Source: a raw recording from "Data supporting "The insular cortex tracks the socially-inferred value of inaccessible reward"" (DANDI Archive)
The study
Male mice learned that a cue predicts a chocolate milkshake. On separate days the cue came with the reward out of their reach while three other mice, one other mouse or no mouse could get it. Each session was followed by innocuous and painful stimuli. The authors ask how the insula represents a reward only others can reach, and whether exclusion changes responses to pain.

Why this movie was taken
It is one of many recordings made to compare these conditions; this excerpt was not chosen for its content and may be uneventful. It is a one-mouse exclusion session: one other mouse can get the reward. Awake wild-type male C57BL/6J Cage20-M3, highest social rank in its cage; anterior insular cortex, one-photon miniscope through a GRIN lens. GCaMP7f brightens when neurons are active. Left: fluorescence, fixed contrast. Right: dF/F, same field, against each pixel's 25th percentile in this clip (black -4.6%, white +42.2%). 200 frames, 0.3 s apart, each averaging 3 raw frames; 0-59.7 s, taken 26.6 min into a 54 min recording. Cue times and scale are not recorded. Stored motion-corrected and apparently spatially filtered: dF/F is only relative, and dark halos around active cells may be artefacts.

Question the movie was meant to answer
Which parts of the field change in fluorescence during this minute, when, and do they change together or separately?

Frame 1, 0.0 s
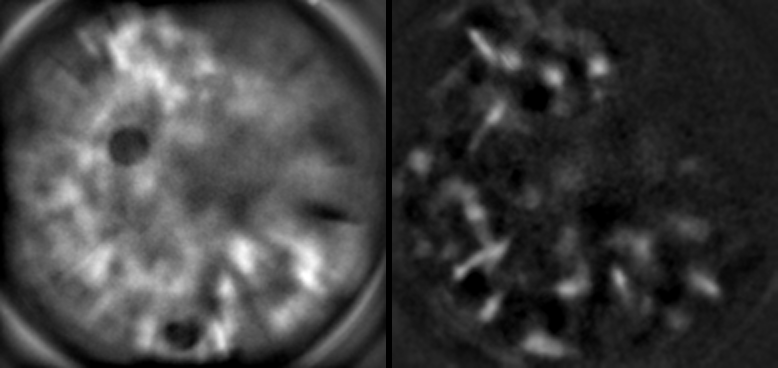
Anterior insular neurons expressing GCaMP7f sit beneath the lens in an awake mouse. When such a neuron fires, calcium enters through voltage-gated channels and binds the sensor; fluorescence rises quickly and then decays over several hundred milliseconds or longer as calcium is pumped out, so closely spaced spikes merge. From other work, the insula combines taste, visceral, pain and social signals, and its pyramidal cells exchange excitation under the restraint of local interneurons. The experiment asks how this network represents a reward that only a cagemate can reach, but without cue times no activity here can be tied to an event.

The network is already sparsely active: a scattered minority of cells is above its own low baseline, while much of the tissue, including a broad sector with few distinct sources, stays near it. Several active sources combine a rounded body with a tapering process, probably a soma and proximal dendrite filled with calcium. Pyramidal dendrites could lie in the image plane because the insula faces sideways, though lens aberration or overlapping cells could also stretch these shapes. The raw fluorescence is patchy, reflecting expression, depth and out-of-focus neuropil as well as activity, so bright tissue is not necessarily active. One frame cannot show whether these cells fired together or are at different stages of decay.

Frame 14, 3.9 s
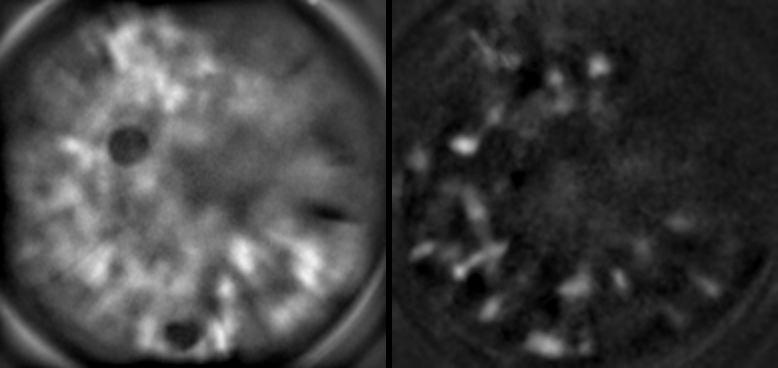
The neurons active at the start are winding down at different rates while single sources switch on separately, so no new shared burst occurs here. The elongated cell and its neighbours in the upper cluster lose about half their signal within three to four seconds, as do several sources in the lower right. The round source beside the cluster and the cell at the lower rim fade less, and one end of the forked source strengthens again from about 2 s. Because most of the starting set only fades, those cells could still have been recruited together before the first frame. In axon terminals in brain slices, jGCaMP7f loses half its signal in roughly a tenth of a second (PMC12045362), so fades this slow suggest either tapering firing or slow calcium clearance, and the frames cannot separate them.

Meanwhile a cell near the left edge steps up between 0.9 and 1.8 s and stays on. Another, at the far end of the fading tapered cell's process, is faint at 3.3 s and among the brightest by 3.9 s, and it also brightens in the raw fluorescence. This steep rise fits a fresh burst. It is probably a separate neuron, because the tapered cell keeps dimming and no calcium front travels along its process.

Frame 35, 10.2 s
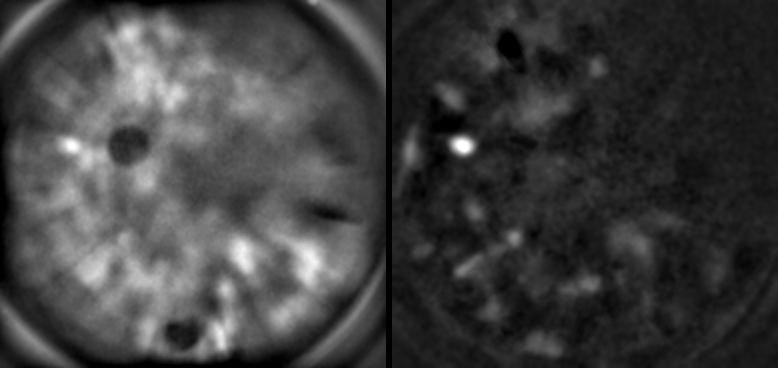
The neuron that switched on at about 3.9 s now dominates the field. It climbs steeply until about 5.5 s and stays bright through 10.2 s, also standing out in the raw fluorescence. Its signal sags near 8 s and then recovers, which fits renewed firing better than one burst decaying slowly. Clipping at its centre hides finer changes.

Most cells active earlier decline instead: the round source in the upper cluster and several in the lower field fade over seconds, without a common offset. The forked source is probably overlapping cells rather than one neuron, since one arm fades to a compact body while the other persists and a new spot lights at its far end from about 9 s. At the left edge, the old source simply keeps fading, and a separate elongated neighbour comes on from about 8 s.

Patches in the upper cluster fall below baseline at different times. A lower patch, already dark at the start, partly recovers while tissue beside it sinks from about 3.5 to 9.6 s, and an upper patch sinks from about 8 s. As the baseline is each pixel's own lower quartile, such dips may only mean that cells there are quieter than usual, perhaps through inhibition, though filtering artefacts could contribute.

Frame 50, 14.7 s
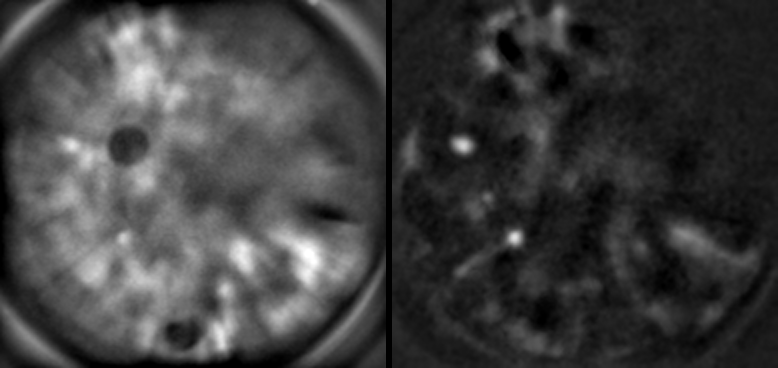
Several separate parts of the network become active within about a second, from roughly 9.6 to 11 s, the broadest rise so far. Tissue in the lower part of the upper cluster, which had been dark, brightens together with a patch at the inner side of the left dark body, an elongated source and its neighbour in the lower field, a source near the lower right rim and the spot on the forked source. A diffuse glow spreads through the central tissue at the same time and then fades, probably from neuropil or out-of-focus cells. Shared input or a brief change of network state could explain this overlap, but much of the field stays quiet and the signals then diverge.

The spot on the persisting arm rises until about 11.5 s and holds while its process dims, so overlapping cells remain more likely than one soma and dendrite. The elongated lower-field source persists. Two more upper-cluster sites step up by 12 and 12.6 s.

The dominant neuron stays bright to about 12 s, then fades without going out by 14.7 s; its firing may have tapered or stopped while calcium cleared slowly. The upper dark patch nearly recovers by 12 s, then returns by 14.7 s.

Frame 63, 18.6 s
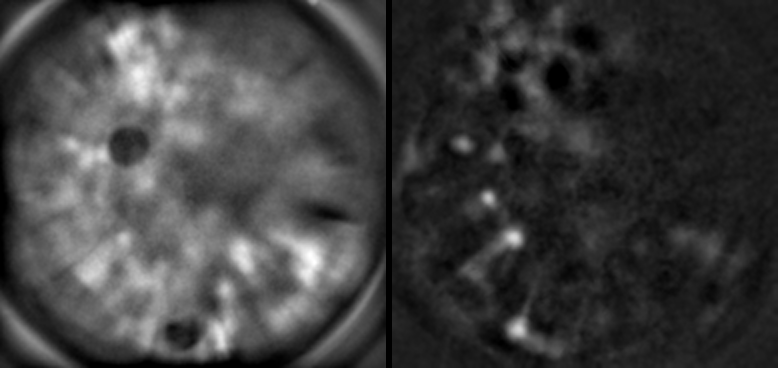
The active set turns over again, and this time two separated neurons come on almost together. A small cell between the compact left-hand source and the forked source strengthens from about 15.3 s and reaches its plateau by 16.2-17.4 s. A cell at the lower rim brightens sharply from 14.7 to 15.9 s, peaks near 17.4 s and remains bright at 18.6 s. A faint, thin process pointing inward lights with it, whereas the broader tail beside it was already lit and barely changes, so the tail is probably the rim source seen earlier. Shared input could explain the near-coincident onsets, but one pairing could be chance.

The forked source's spot stays bright while its process brightens and broadens from 16.8 s, so a neighbouring dendrite or cell has probably joined it. The elongated source in the lower field and the compact left-hand source fade over seconds.

A dark patch beside the rim cell predates that cell's rise and lifts by 18.6 s while the cell is still bright, so a halo from this cell alone does not explain it. Tissue there may simply have been quieter than its own usual level.

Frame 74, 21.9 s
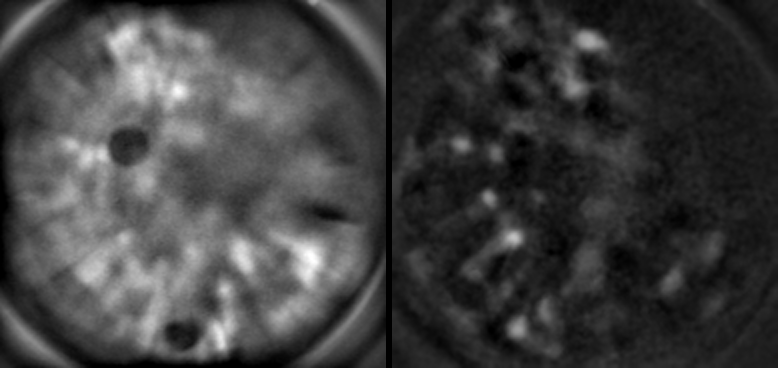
A loose group of separated neurons comes on between about 18.6 and 19.8 s. A small cell beside the compact left-hand source leads at 18.6 s. A source beside the rim cell, a round one across the lower field, a weak one in the central lower tissue and one at the top of the upper cluster follow within about a second. The onsets are staggered, so shared input is possible but not shown.

In the upper cluster, two neighbouring sites then strengthen in turn. The uppermost dark patch lifts by 19.2 s and the source beside it climbs steadily to 21.6 s. The larger patch below stays dark until 20.7 s, then lifts, and a source at its edge is bright by 21.9 s, clearly in the raw fluorescence too. Both patches were dark before these sources lit, so halos from them cannot explain the dips. The dark sites may simply be cells still quiet relative to their own usual level, since the baseline includes part of each cell's active time. A third patch beside them deepens by 19.8 s and is still dark.

The rim cell and its process fade. A weak central glow shifts and spreads downward, probably neuropil or out-of-focus cells.

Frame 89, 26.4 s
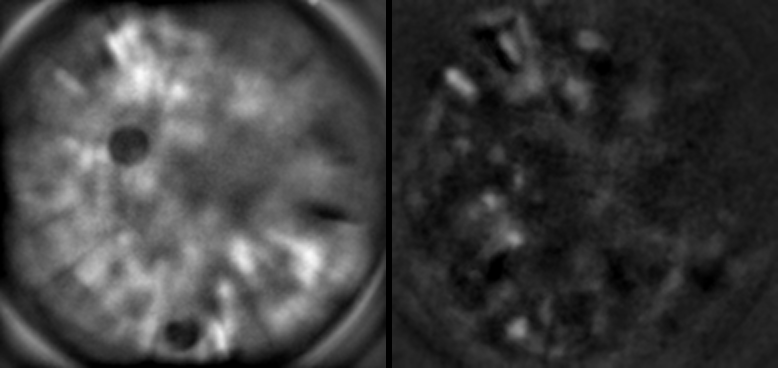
A new set of neurons is coming on at the upper edge while most of the previous set winds down. The clearest recruit, beside the upper cluster, is quiet at 24.9 s, bright by 25.8 s and stronger still at 26.4 s, also emerging in the raw fluorescence, so a fresh burst is likely. Within the cluster, a patch sinks below baseline from 22.8 to 24.9 s as tissue beneath it brightens, then breaks into adjacent bright and dark bands by 26.4 s. One cell pausing while neighbours fire could explain this, but so could local tissue movement.

The two recently activated upper sources fade gradually, as do the left-hand sources. The forked source loses its process well before its spot, favouring separate cells.

The new source, the bright band and the forked source's process all point away from the lens centre. Off-axis lens aberration therefore probably stretches them, weakening my earlier dendrite interpretation.

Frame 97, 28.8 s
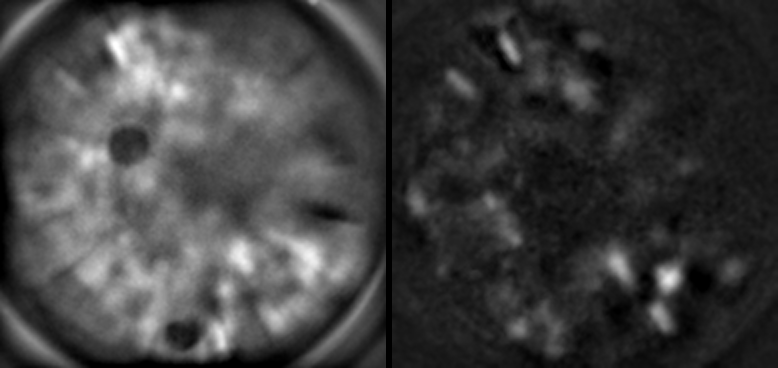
A compact group of neurons in the lower field is recruited within about 1.5 s. A cell near the outer margin brightens first, from about 26.7 to 27.3 s, then weakens slowly. An elongated neighbour rises from 27 s and is bright by 27.9 s. A round cell and a second elongated one then climb together from about 27.6 s, still strong at 28.8 s as the first elongated cell dims. These sites were dim just beforehand but not silent all along: the round cell's site was moderately active around 20-21 s and tissue at the first elongated cell's site around 11-13 s. Local excitation or shared input could explain why neighbours now join in sequence, but 0.3 s sampling cannot show which cell drives which. A weak diffuse glow beside the second elongated cell could be active neuropil or deeper cells. Both elongated sources point away from the lens centre, as aberration predicts.

The dark patch between the marginal and round cells predates them, so their halos did not create it, though they may deepen it.

Elsewhere, a left-edge source brightens separately while the upper-edge recruit and forked source fade. The dark patch beside the forked source lifts by 28.5 s, so this is not a field-wide burst.

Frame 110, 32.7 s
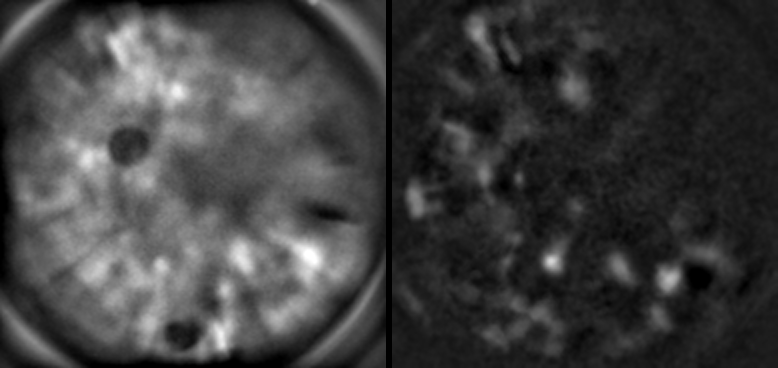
The neurons recruited together in the lower field now wind down at their own rates as activity moves to the left and centre. The round cell fades least, keeping about three quarters of its peak at 32.7 s, while its two elongated neighbours lose more. It may still be firing, although slow calcium clearance could also prolong its signal. The dark patch beside it remains deep as the round cell dims, so that cell's halo alone does not set its depth; a faint arc of tissue brightens along its far side by about 32.4 s.

A central lower cell comes on from about 30 s, first looking diffuse, sharpens by 31.5 s and climbs to 32.7 s, also emerging in the raw fluorescence. The surrounding glow leads the core by only about one sample, so an order of neuropil before soma is not secure.

On the left, one source rises from 29.4 s, peaks just after 30 s and fades, and a neighbour comes on by 32.1 s. The first appears to extend a process along the edge of a dark body, where overlapping cells could contribute. The left-edge source strengthens by 30 s. In the upper cluster, the bright band fades as its outer neighbour rises, and a dark patch deepens, then lifts by 32.1 s.

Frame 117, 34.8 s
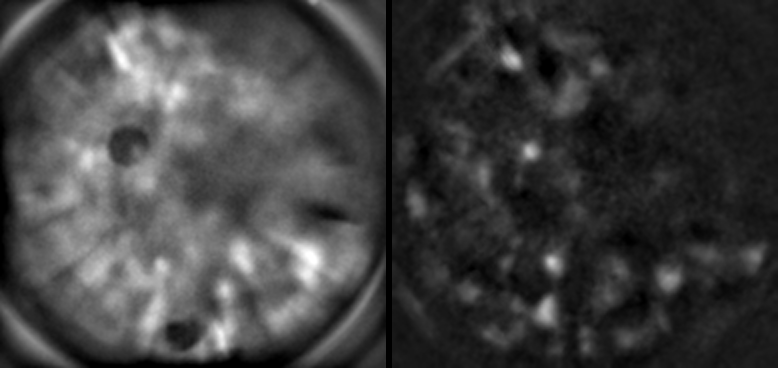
Several widely separated neurons come on within about 1.5 s, though other cells fade. The number of sites is similar to that in the rise near 10 s, but the newly active tissue is less extensive. By 34.2 s an upper-cluster cell is bright, and it also stands out in the raw fluorescence. So are a source beside the lower dark body, where a weak glow preceded it, and a weaker one at the right margin. Shared input could link them, but with many cells turning over independently, a coincidence of this size could also be chance. Thin bands and dark stripes that appear at the same time are harder to assign to cells.

A small round source, absent at 33.0 s and bright by 33.9 s, lies within the inner edge of the left dark body. A cell there has probably fired, although its low baseline exaggerates its dF/F. A thin link to an already lit spot shows by 34.5 s and weakens, too briefly to prove a dendrite.

The deep dark patch beside the lower round cell lifts by 33.6 s while that cell stays bright, further evidence against a simple halo. The left-edge source dims, and the elongated lower neighbour keeps fading.

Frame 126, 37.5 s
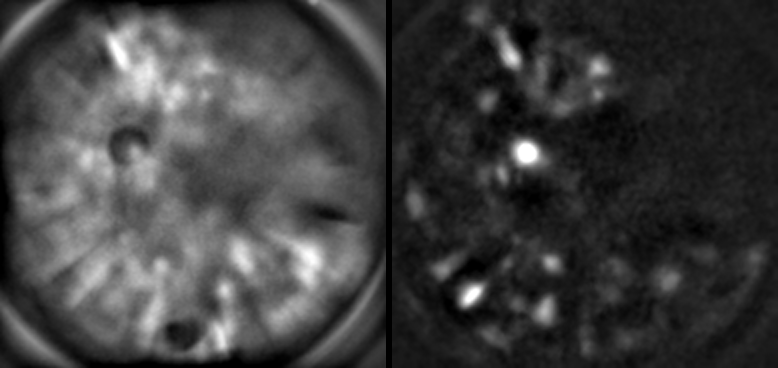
The small source at the left dark body now climbs for nearly three seconds to about 70% above baseline at 37.5 s, beyond the display limit. The raw fluorescence fills in the body's lower inner part, and the gain there is nearly as large as that of the neuron that dominated earlier, so the low baseline exaggerates the relative change but does not create it. The outer wall of the dark body stays in place, which argues against a shifting or widening vessel. A cell beside or over it, firing repeatedly and accumulating calcium, is the likeliest cause.

Other neurons come on separately. An upper-cluster cell builds to about 36 s, and a small neighbour joins from 36.3-36.6 s. A round source nearby is clear by 36.0 s, peaks near 36.3-36.6 s and loses almost half its signal by 37.5 s, which fits a brief burst. In the lower left, a faint source brightens sharply from 35.7 to 36.6 s, and a parallel source then rises beyond a dark stripe. The stripe darkens as both of its flanks brighten, as a filtering halo would. The upper-edge cell also lengthens beside a dark band, perhaps because an overlapping neighbour joins. The lower round cell and right-margin source fade.

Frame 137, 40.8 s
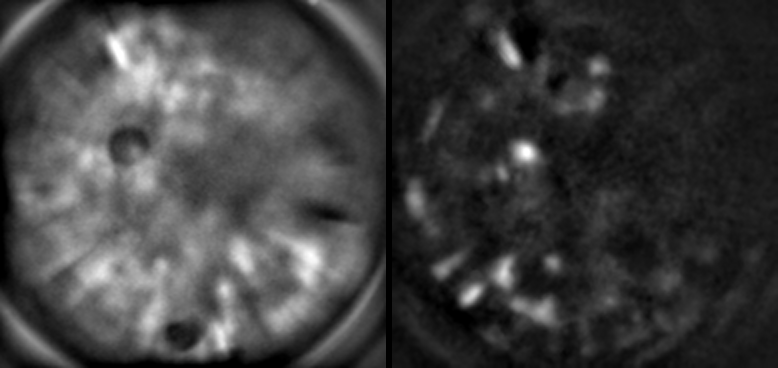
Activity shifts toward the lower left, where a neuron inward of the two parallel bands is recruited slowly. It is faint at 38.1 s and climbs through 40.8 s, also brightening in the raw fluorescence. Calcium building over more than two seconds fits repeated firing better than one burst. A source near the lower rim broadens by 40.8 s, probably as an adjoining cell becomes active, and the left-edge source strengthens from 40.2 s. In the upper cluster, the small neighbour catches up with the fading cell above it, while the lower round cell keeps dimming.

The source at the left dark body is already past its peak: it declines steadily from about 70% above baseline to about 40% by 40.8 s, although the display hides this until about 39 s. The body's lower inner part dims with it but is still far brighter than before. The body's outer wall does not move, which favours a cell firing less, or clearing calcium slowly, over tissue moving. The dark patch below it lifts in step, so a halo is plausible there.

The lower-left dark stripe also lifts as its flanking bands weaken, which fits a halo from them. Onsets remain staggered.

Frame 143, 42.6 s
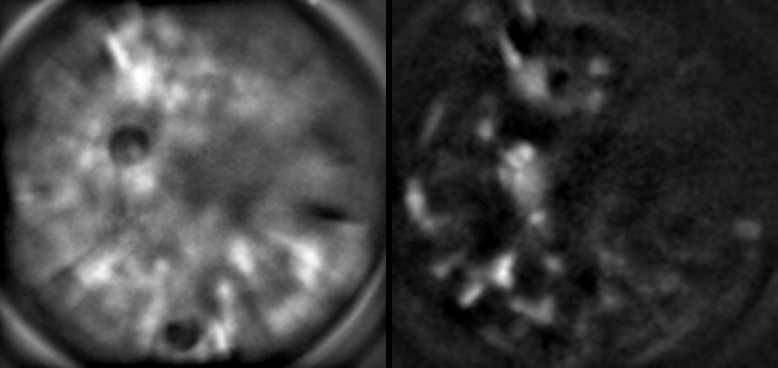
The network now recruits two neighbouring patches of tissue, above and below the left dark body, over about a second and a half. Below it, a diffuse glow is visible by 41.1 s and strengthens steadily to 42.6 s, also in the raw fluorescence. A compact spot at its far end emerges by 42.0 s and brighter structure near its head by 42.3 s, while the saturated source there declines. This broad, slow rise probably reflects neuropil or deeper neurons, with several cells joining, rather than one cell's calcium spreading. In the upper cluster, tissue beside the elongated cell brightens from 41.7 s, again in both views. Overlapping rises suggest shared input or local excitation.

Between these patches, tissue sinks below baseline as both brighten. Inhibition could do this, but the timing fits a filtering halo well, and slight movement of the dark body remains possible.

A small cell beyond the body comes on by 42.3 s and a right-margin source by 42.6 s. Two lower-left sources fade while their inward neighbour stays bright, so activity is still not field-wide.

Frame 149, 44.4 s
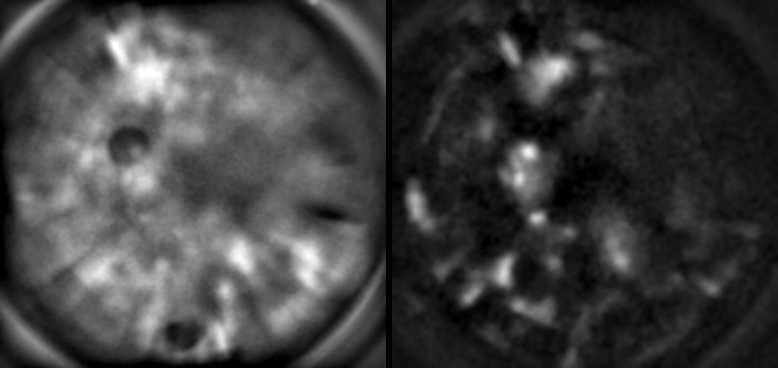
The two patches recruited together now develop differently, and the lower one begins to resolve into individual neurons. Below the left dark body, one compact spot is strong by 43.5 s. The spot near the head reverses its long decline and brightens again from about 43.5 to 44.4 s, a second burst at that site. The diffuse glow between them weakens slightly, while the small source at the far end keeps strengthening. Several cells firing on their own schedules fit this better than one shared calcium rise, supporting the earlier reading.

In the upper cluster, activity shifts to the neighbouring tissue. A small dark patch there lifts by 43.5 s, and its border is the brightest part by 44.4 s, so a halo alone does not explain the dip. A cell that had been quiet and then fired would fit. Two nearby small sources fade as the upper-edge cell begins to rise.

In the lower field, the second elongated cell of the group seen at 28 s comes on again from about 42.6 s and peaks near 44.1 s. Its core and the glow around it rise together, so one blurred source could produce both. The right-margin source fades as a cell near the lower right rim begins to brighten by 44.1 s. Thin bands at the rim are not clearly cellular.

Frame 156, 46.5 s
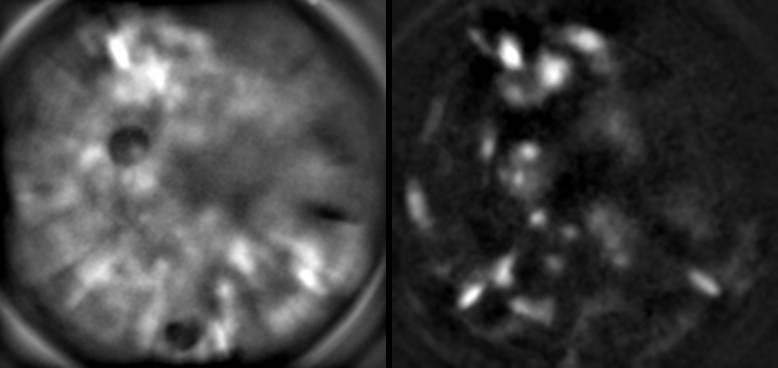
Several widely separated neurons build up activity together, one of the broader overlaps so far. The cell toward the lower right rim, already rising at 44.1 s, climbs to its peak near 45.6 s. The upper-edge cell climbs gradually to about 46 s and the elongated upper-cluster cell more slowly. The outer lower-left cell, active at a lower level until then, is the steepest, nearly doubling its signal from about 45.0 to 46.2 s. Sustained rises fit repeated firing, and shared input could link these cells, but their onsets and speeds differ.

In the upper cluster, the broad patch resolves by 45.6 s into a bright cell and a weaker arc, probably from adjoining cells. Dark flanks deepen as these sources brighten, which fits filtering halos.

A small cell on the outer side of the left dark body comes on by 45.6 s. Below the body, the head spot and the surrounding patch fade again, while the small source farther down stays bright. The left-edge source dips only slightly, and the lower-field cell that peaked at 44.1 s loses about half its signal. Recruitment is still selective.

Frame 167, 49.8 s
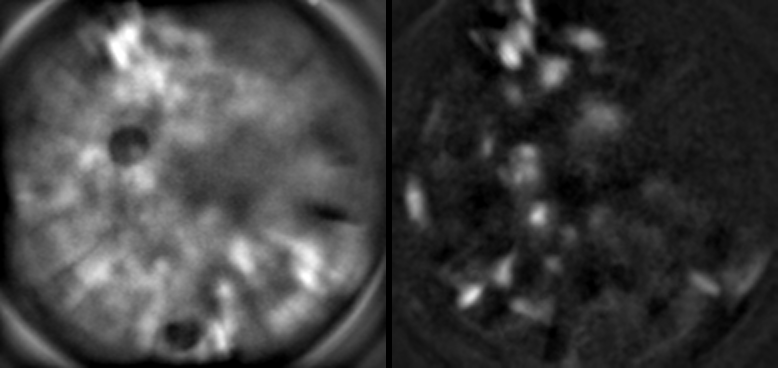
The neurons that built up together now decline at different rates, while neighbours in the upper cluster are newly recruited. The lower-right rim cell loses about a third of its signal over three seconds and the upper-edge cell follows at a similar pace; tapering firing or slow calcium clearance could produce this. The elongated upper-cluster cell barely changes, which fits continued firing. The left-edge source rises to a new peak near 47.7 s and stays active. Beside the elongated cell, a thin band visible by 47.7 s is bright by 48.3-48.6 s, and the raw fluorescence broadens there, favouring a second cell firing. Another source at the field's upper margin climbs strongly from about 48.6 to 49.8 s, probably a further active cell, though it lies close to the edge.

In the centre, a diffuse glow strengthens and becomes rounder while the one below it fades, probably reflecting separate patches of neuropil or deeper cells. Below the left dark body, the spot near its head weakens as tissue between the two spots brightens by 49.2 s, and the small round source farther down strengthens slightly. Adjoining cells firing in turn would explain this. The right-margin band brightens too, but its source is unclear.

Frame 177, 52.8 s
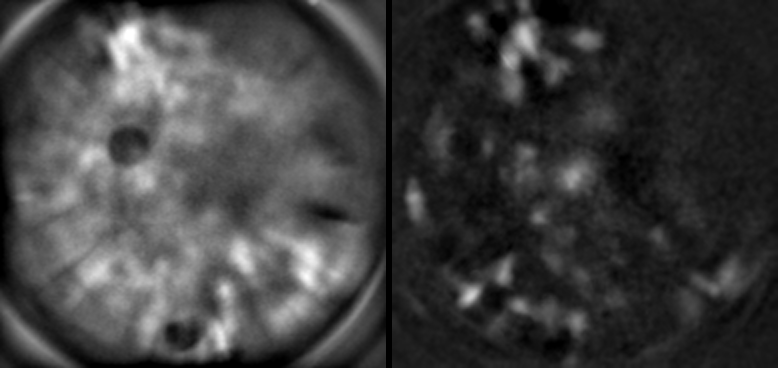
A new central neuron, or a small group of them, is recruited as its active neighbours wind down. A compact core begins to rise at about 50.4 s and climbs through 52.8 s, so repeated firing is likely. The soft surround follows the core by a few tenths of a second, which suits a somewhat out-of-focus cell or neuropil activated with it, rather than input arriving first. The earlier central glow fades in place and the tissue between stays dim, so calcium is not spreading from one to the other. The patch below the left dark body and the small round source also decline.

In the upper cluster, activity is redistributed. A cell at its lower edge builds modestly from 50.4 to about 51.9 s and holds, while the elongated cell and the round source beside it fade and the adjoining band stays bright. An outer source emerges by 51.3 s beside a dark patch, so a halo may contribute there.

Near the lower rim, separate spots join an active source. One appears by about 52 s and is still climbing at 52.8 s, probably as adjoining cells fire. Turnover remains local and staggered.

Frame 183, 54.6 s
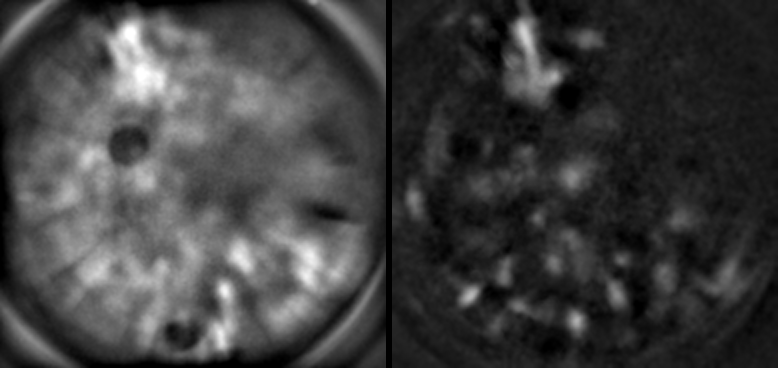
Neurons in the lower field are recruited in a loose group while the central cell and the left-edge source fade slowly. An elongated cell, faint at 53.1 s, is bright by 53.4 s and persists. A small neighbour and a weaker source farther out join by 53.4-53.7 s. The round cell of the group that fired together at 28 s begins to brighten again by 54.6 s. Nearby, a weak diffuse glow broadens to about 54.0 s, then fades as a compact spot stands out at the site of the central lower cell recruited at 30 s. Shared input could explain these overlapping onsets. A separate weak glow forms below the left dark body by 54.0 s.

In the upper cluster, a cell on the inner side strengthens from 53.7 s. The dark gap beside it then fills by 54.6 s, and the raw fluorescence brightens there, favouring newly active cells. A dark patch opens on that cell's far side as the outer sources fade; it may be a halo or tissue that has become quieter.

